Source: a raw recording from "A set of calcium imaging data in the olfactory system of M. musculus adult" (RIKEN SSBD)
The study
In vivo two-photon GCaMP imaging of the adult mouse olfactory system, from sensory neurons to mitral/tufted cells, comparing activity during nasal airflow and during odors at several dilutions.

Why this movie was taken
It is one recording of many, and may be uneventful. The stimulus is an increase in nasal airflow (rates unknown) during artificial sniffing, one cycle per 0.6 s (inferred). A listed companion trial uses amyl acetate instead. The region is olfactory bulb glomeruli; the signal is inferred to come from mitral/tufted cell dendrites. GCaMP (variant not recorded) brightens when calcium rises. Both panels show the same 509 x 24 µm strip, 0.66 µm per pixel, enlarged 3x. Top, gray: lightly smoothed fluorescence. Bottom: dF/F against the mean of 36-41 s, blurred by 4 µm: black no change, red +30%, yellow +80%, white +150% or more, blue -25%, cyan -50%. There are 264 frames, 0.106 s apart, each the mean of 3 scans, covering 36.0-63.9 s of a 70 s recording. Stimulus times are not recorded; onset near 43 s is only inferred from sampled trials of the series. No stimulus or breathing trace exists. Motion, bleaching and detector offset are uncorrected, so shifts or drift can mimic signal changes.

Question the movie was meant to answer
Does the calcium signal in this strip change when nasal airflow is increased, and if so where, when and in which direction?

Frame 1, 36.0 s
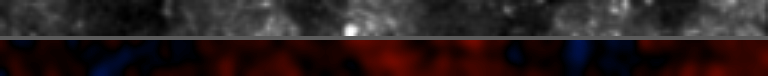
The strip crosses the glomerular layer of the olfactory bulb, where sensory axons carrying the same odorant receptor converge and excite the apical dendritic tufts of mitral and tufted cells. The brighter, mottled patches are probably glomerular neuropil filled with GCaMP-expressing dendrites, separated by dim gaps where cell bodies, vessels or unlabelled tissue may lie. One compact, very bright spot beside a central patch could be a tufted cell body or a thick dendrite.

In other work, sniff-locked activity without odor is thought to arise at least partly from mechanosensation by olfactory sensory neurons (PMC7378796), so airflow alone can drive glomeruli in time with breathing. Local interneurons can counter that drive by inhibiting axon terminals and mitral/tufted dendrites. Stronger airflow could therefore raise calcium in some glomeruli and lower it in others, and the experiment tests which.

The dendrites now appear to be in their ongoing baseline state. Calcium is only slightly above the reference mean, by roughly 8% in the central patch and 5% at the close-up end, while a few narrow areas sit slightly below. Because this frame belongs to the reference period, these differences probably reflect spontaneous or sniff-linked fluctuation, noise or slight movement; one frame cannot separate them.

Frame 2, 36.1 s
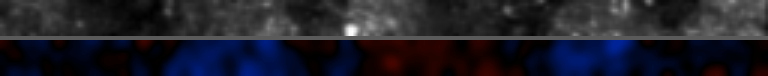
The glomeruli on either side of the central patch drop below their reference level together, while the central patch stays slightly above its own. Both flanking patches, near or slightly above the mean a tenth of a second ago, are now roughly 7-8% below it. The central elevation has halved to about 4%, and the dim neighbouring tissue shares it at similar strength, so that tissue may hold sparse dendrites of the same unit.

If the dip reflects calcium, mitral/tufted dendrites may be leaving the active phase of a sniff cycle, as excitation from sensory axons wanes and periglomerular inhibition persists. However, a single broad, small fall within one frame could equally be a small focus shift or detector noise. Only recurrence at about 0.6 s would favour sniff coupling. This is still within the reference period, well before the inferred airflow increase, so it shows baseline variability rather than an airflow response.

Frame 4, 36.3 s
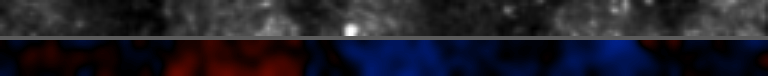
The glomeruli now fluctuate out of step. The patch on the far side of the bright spot from the central glomerulus stays low until 36.2 s, then rises within about a tenth of a second from roughly 10% below its reference to 5% above it. The central glomerulus meanwhile slides from slightly above its mean to about 8% below it, and the other flanking patch, though just past its own low point, is still about 7% below.

Because the rise fills one patch of neuropil and stops near its edges, while the bright spot stays in place, a uniform focus shift or detector fluctuation is now less likely than the last note allowed; local tissue movement remains possible. A fast, glomerulus-wide rise fits a synchronous volley from its sensory axons depolarizing the mitral/tufted tufts. Neighbouring glomeruli could peak at different sniff phases because their receptor inputs differ in latency or because periglomerular inhibition delays some of them. One rise cannot establish a rhythm, and this is still baseline.

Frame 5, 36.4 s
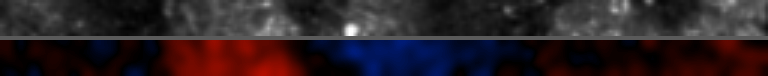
Glomeruli across the strip are now activating with staggered timing. The glomerulus that rose first keeps climbing, to roughly 14% above its reference mean and 20% in its brightest parts. The flanking glomerulus on the opposite side of the central one trails it slightly, recovering from about 12% below its mean at 36.2 s to just above it, and the neuropil at the end of the strip beyond it rises to about 6% above. The central glomerulus stays about 8% below its mean.

The continued rise of the first glomerulus across two frames makes single-frame noise a poorer explanation, and the fixed position of the bright spot argues against a large sideways shift. A staggered rise fits one inhalation recruiting sensory axons with different latencies, with mitral/tufted dendrites following their own glomerulus's input; it does not sweep in order along the tissue, since the far neuropil moves nearly with the first unit. The central glomerulus was elevated at 36.0 s, so if it is a late-phase unit, it should recover by about 36.6 s. This is still baseline, so it bears on sniff-linked rhythm, not on increased airflow.

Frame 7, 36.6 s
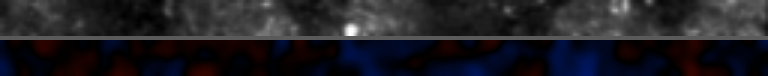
The first-rising glomerulus is now ending its brief activation: its mitral/tufted dendrites fall from roughly 14% above their reference at 36.4 s to about 9% at 36.5 s, then to near the mean. The opposite flanking glomerulus holds slightly above its mean until 36.5 s, then slips to about 4% below it, while the neuropil beyond it also returns to baseline.

This fits sensory input waning after one inhalation, with periglomerular inhibition probably helping to end it. The flanking glomeruli were last leaving a near-baseline or slightly raised state at 36.0-36.1 s, so their decline recurs after roughly 0.5-0.6 s, which is compatible with the sniff period, though one repeat is not proof.

The central glomerulus recovers only partly, to about 3% below its mean, not to its 36.0 s elevation. That weakens the late-phase prediction, unless its peak comes slightly later or its level also wanders slowly. No airflow increase is implied yet.

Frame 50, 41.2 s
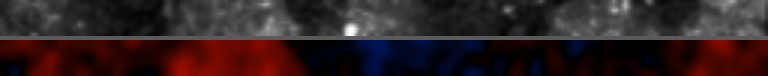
The mitral/tufted dendrites are still cycling with the sniff, and each glomerulus keeps its own timing. The glomerulus on the far side of the bright spot has pulsed about every 0.6 s since 36 s; in the latest cycle it is about 10% above its reference at 40.6-40.7 s, falls to roughly 14% below by 41.0 s, and climbs to about 13% above by 41.2 s. This regular recurrence strengthens the sniff-coupling reading. The opposite flanking glomerulus stays high until 40.8 s and reaches a shallow low at 41.0-41.1 s, while the neuropil beyond it rises with the early unit.

The early glomerulus rises in about two frames and falls over three, as expected if a synchronous sensory volley is followed by calcium clearance and inhibition. Staggered timing argues against movement as the sole cause. The central glomerulus peaks about 0.1 s after the early one in each cycle, and now turns upward only as the early one nears its peak, which supports a late sniff phase. Its level also wanders slowly between cycles, which explains why its expected recovery near 36.6 s was incomplete.

The stronger elevation now than at 36.6 s reflects sniff phase, not a new state; no airflow response is evident yet.

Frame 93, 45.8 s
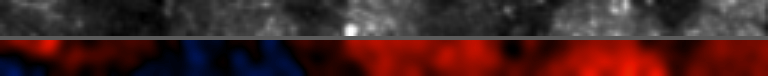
Sensory drive to the bulb has jumped, and every major glomerulus in the strip responds, though to different degrees. At about 43.5 s mitral/tufted calcium climbs within two to three frames. The flanking glomerulus beyond the central one peaks near 75% above reference at 44.4 s, the neuropil beyond it near 65% at 43.8 s, the early glomerulus near 40% and the central one near 30%. The central glomerulus joins about a frame late, in keeping with its later sniff phase.

The dendritic texture brightens in place, so stronger sensory drive is more likely than movement, and the timing fits the inferred airflow increase. Receptor-dependent mechanosensitivity could explain the grading; local inhibition may limit some units. The bright spot gains less than 10%, so it is probably not a strongly driven cell body, unless its signal is saturated.

Sniff pulses ride on the raised level, and the elevation is already waning. Averaged over a cycle, the flanking glomerulus has dropped from about 60% to below 30%, and it is near 20% in the trough at 45.8 s. The early glomerulus again swings from about 20% above to slightly below reference, while the central one peaks at 45.6-45.7 s as the early one declines.

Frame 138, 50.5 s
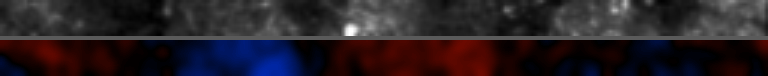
The strong airflow-linked drive has faded in the flanking glomerulus beyond the central one, whose mitral/tufted dendrites no longer hold calcium high through the sniff. Their elevation shrinks with a time constant of about 1.5 s, and by now they peak only about 17% above reference near 50.3 s and return to or slightly below it in the troughs. The early glomerulus loses its rise as quickly and is back to its baseline swing, from about 10% above to 10% below. The neuropil at the strip's end recovers more slowly, averaging near 17% around 48 s and 9% now.

The central glomerulus stays raised all cycle, at about 6-20%, so recovery is uneven. Global bleaching or detector drift fits poorly, although slow local focus drift could contribute, especially in a unit whose baseline already wandered. Probably sensory axons have adapted, presynaptic inhibition has reduced their release, or airflow has fallen back; without a stimulus trace these cannot be separated. In other work, odor habituation of these glomeruli mainly reflected weaker peripheral input rather than exhausted synapses (PMC4585128), and GABA-B inhibition at axon terminals scaled the input without altering its sniff timing (PMC8578712).

Sniff coupling persists: the early glomerulus pulses near 50.2 s with its baseline amplitude, so it is the sustained component, not the rhythm, that has faded.

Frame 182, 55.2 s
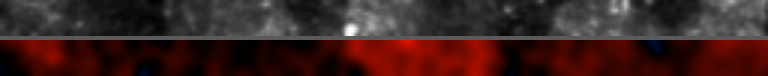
The bulb has largely returned to its resting sniff rhythm, with the central glomerulus still somewhat raised on average. Its mitral/tufted dendrites swing from about 4% at 54.9 s to about 17% at 55.2 s, but the elevation is not held through every cycle: they touch reference near 53.1 s and dip just below it near 54.3 s. Its cycle average sinks from about 12% near 51 s to about 6-7% near 53 s, then partly recovers. The flanking glomerulus beyond it, which showed the strongest sustained rise, now swings from about 8% below to 10% above, so its sustained elevation is gone. The early glomerulus swings similarly, while the neuropil at that far end averages a little above reference.

A wandering central level fits neither steadily fading recurrent excitation nor a fixed shift in excitability. Because it also drifted before the airflow change, slow fluctuation in excitation or inhibition could explain much of it, and so could slow focus drift. The neuropil at the strip's end beyond the early glomerulus is also mildly raised, beside a small below-reference corner that hints at drift there.

The central glomerulus peaks as the early one falls, which supports its later sniff phase.

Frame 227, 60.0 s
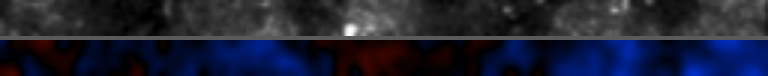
Sensory drive to most glomeruli has stepped down. At about 55.8 s the early glomerulus and the flanking glomerulus beyond the central one drop within about one or two sniff cycles from averages near reference to roughly 13-15% below it, and stay there; the neuropil at that end follows more gradually, to about 12% below by 57 s. Their sniff pulses continue but shrink, by about a third to a half in the flanking glomerulus and that neuropil and by about a fifth in the early one. In the latest cycle the early dendrites fall to about 21% below reference at 59.6 s and recover almost to it by 59.8-59.9 s.

The central glomerulus does not take the step. It softens to a few percent above reference near 56-57 s, pulses up to about 20% from 57.6 to 59.4 s, then drops around baseline at 59.7 s and rises again only slightly. Its fall still trails the early unit's, supporting its later phase.

Reduced airflow acting on adapted sensory axons would lower both the mean level and the pulse size, and fits best; stronger periglomerular inhibition is an alternative. Slow bleaching or drift explains so abrupt a change poorly, and the tissue does not shift sideways, although a sudden focus change cannot be excluded.

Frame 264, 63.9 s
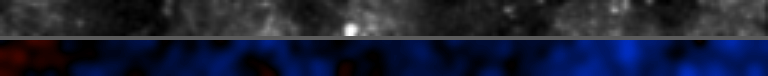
The bulb ends the record in a sniff-locked rhythm, with the airflow-linked elevation gone and most glomeruli still below their starting level. The early glomerulus's mitral/tufted dendrites climb from about 19% below reference at 63.2 s to just above it at 63.5 s, sink to about 18% below by 63.8 s, then start up again. Its average has crept up since 60 s, from about 11% to 8% below, as if excitation were slowly recovering. The central glomerulus peaks about 0.1 s later, near 17% above at 63.6 s, then falls slightly below reference by 63.9 s. Its strong pulse shows that the weak recovery near 60 s was not a lasting loss of drive.

The central pulse fills the dim neuropil beside it and stops at a sharp edge, so what looked like a gap is probably sparsely labelled glomerular tissue sharing that input or timing.

The flanking glomerulus beyond it reaches reference only briefly and shows no recovery on average, while the neuropil past it stays roughly 10-17% low. Persistently reduced excitation or slow focus drift could explain that. Overall, the clearest airflow-linked change was the earlier, transient rise, largest in the flanking glomerulus and that neuropil but shared by the early and central ones; its cause remains unproven without a stimulus trace.

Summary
Sensory axons probably excite mitral/tufted dendrites in each glomerulus once per artificial sniff, while clearance of calcium and local inhibition end each pulse. From 36 to 43.5 s, glomeruli cycled every 0.6 s, by about 10-15% either side of reference. The early glomerulus led, the flanking one beyond the central glomerulus followed by about 0.06 s, and the central one lagged by about 0.1 s.

At about 43.5 s calcium jumped within two or three frames in every major glomerulus. Peaks were near 75% in the flanking glomerulus, 65% in the neuropil at the strip's end beyond it, 40% in the early glomerulus and 30% in the central one. Most of the rise faded over 2-4 s with sniff pulses still riding on it; the strip-end neuropil and the central glomerulus stayed mildly raised longest. At about 55.8 s the early and flanking glomeruli stepped to about 13-15% below reference; the strip-end neuropil followed more gradually, and sniff pulses shrank in all three. The central glomerulus did not step and still pulsed at 63.6 s.

Adaptation during maintained airflow, then its withdrawal, is the preferred but unproven reading. The amyl acetate trial of the same strip also changes at 43.5 s and steps down in the flanking glomerulus near 55.3 s, so both times probably mark stimulus onset and offset.

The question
Largely yes. Calcium rises across the strip at 43.5 s, close to the inferred airflow increase: most in the flanking glomerulus and strip-end neuropil, clearly in the early and central ones, and little (about 10%) at the opposite end. No glomerulus fell at onset. The flanking and early rises were mostly over by 47 s. Decreases came at about 55.8 s, in the early and flanking glomeruli and the strip-end neuropil but not the central one, and lasted to 63.9 s with slight recovery in the early one. Sideways movement was negligible and slow bleaching cannot make either step. Without a stimulus trace, and with focus unmonitored, one trial cannot prove that airflow caused them.

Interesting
1. The flanking and early glomeruli lose their rise with a time constant of about 1.5 s, then undershoot from 55.8 s. This could be sensory adaptation or presynaptic inhibition, exposed when airflow falls. The time course is clear, the mechanism a guess. In other work, odor habituation mainly reflected weaker peripheral input (PMC4585128). Record airflow, vary step length, and image axon terminals with and without GABA-B blockade.

2. The strip-end neuropil rises about 65% here but shows no rise at 43.5 s in the amyl acetate trial, where the flanking glomerulus responds strongly and halves in about half the time. Input to that neuropil may be more sensitive to flow than to this odor, while the flanking glomerulus receives both drives. I am fairly sure of the contrast, from one trial each. Repeat with graded airflow and several odors. Slow drift in the central glomerulus occurs in both trials, so its persistence here may not be airflow-specific.

3. The central glomerulus peaked after the early one in every cycle that could be paired, by about 0.1 s before, during and after the rise, although calcium levels changed greatly. In other work airflow raised response amplitude in several glomeruli without changing phase (PMC12506969), which this fits. Timing could thus stay a stable label while amplitude reports flow. Each cycle has only about six frames, so use faster line scans aligned to a pressure trace.

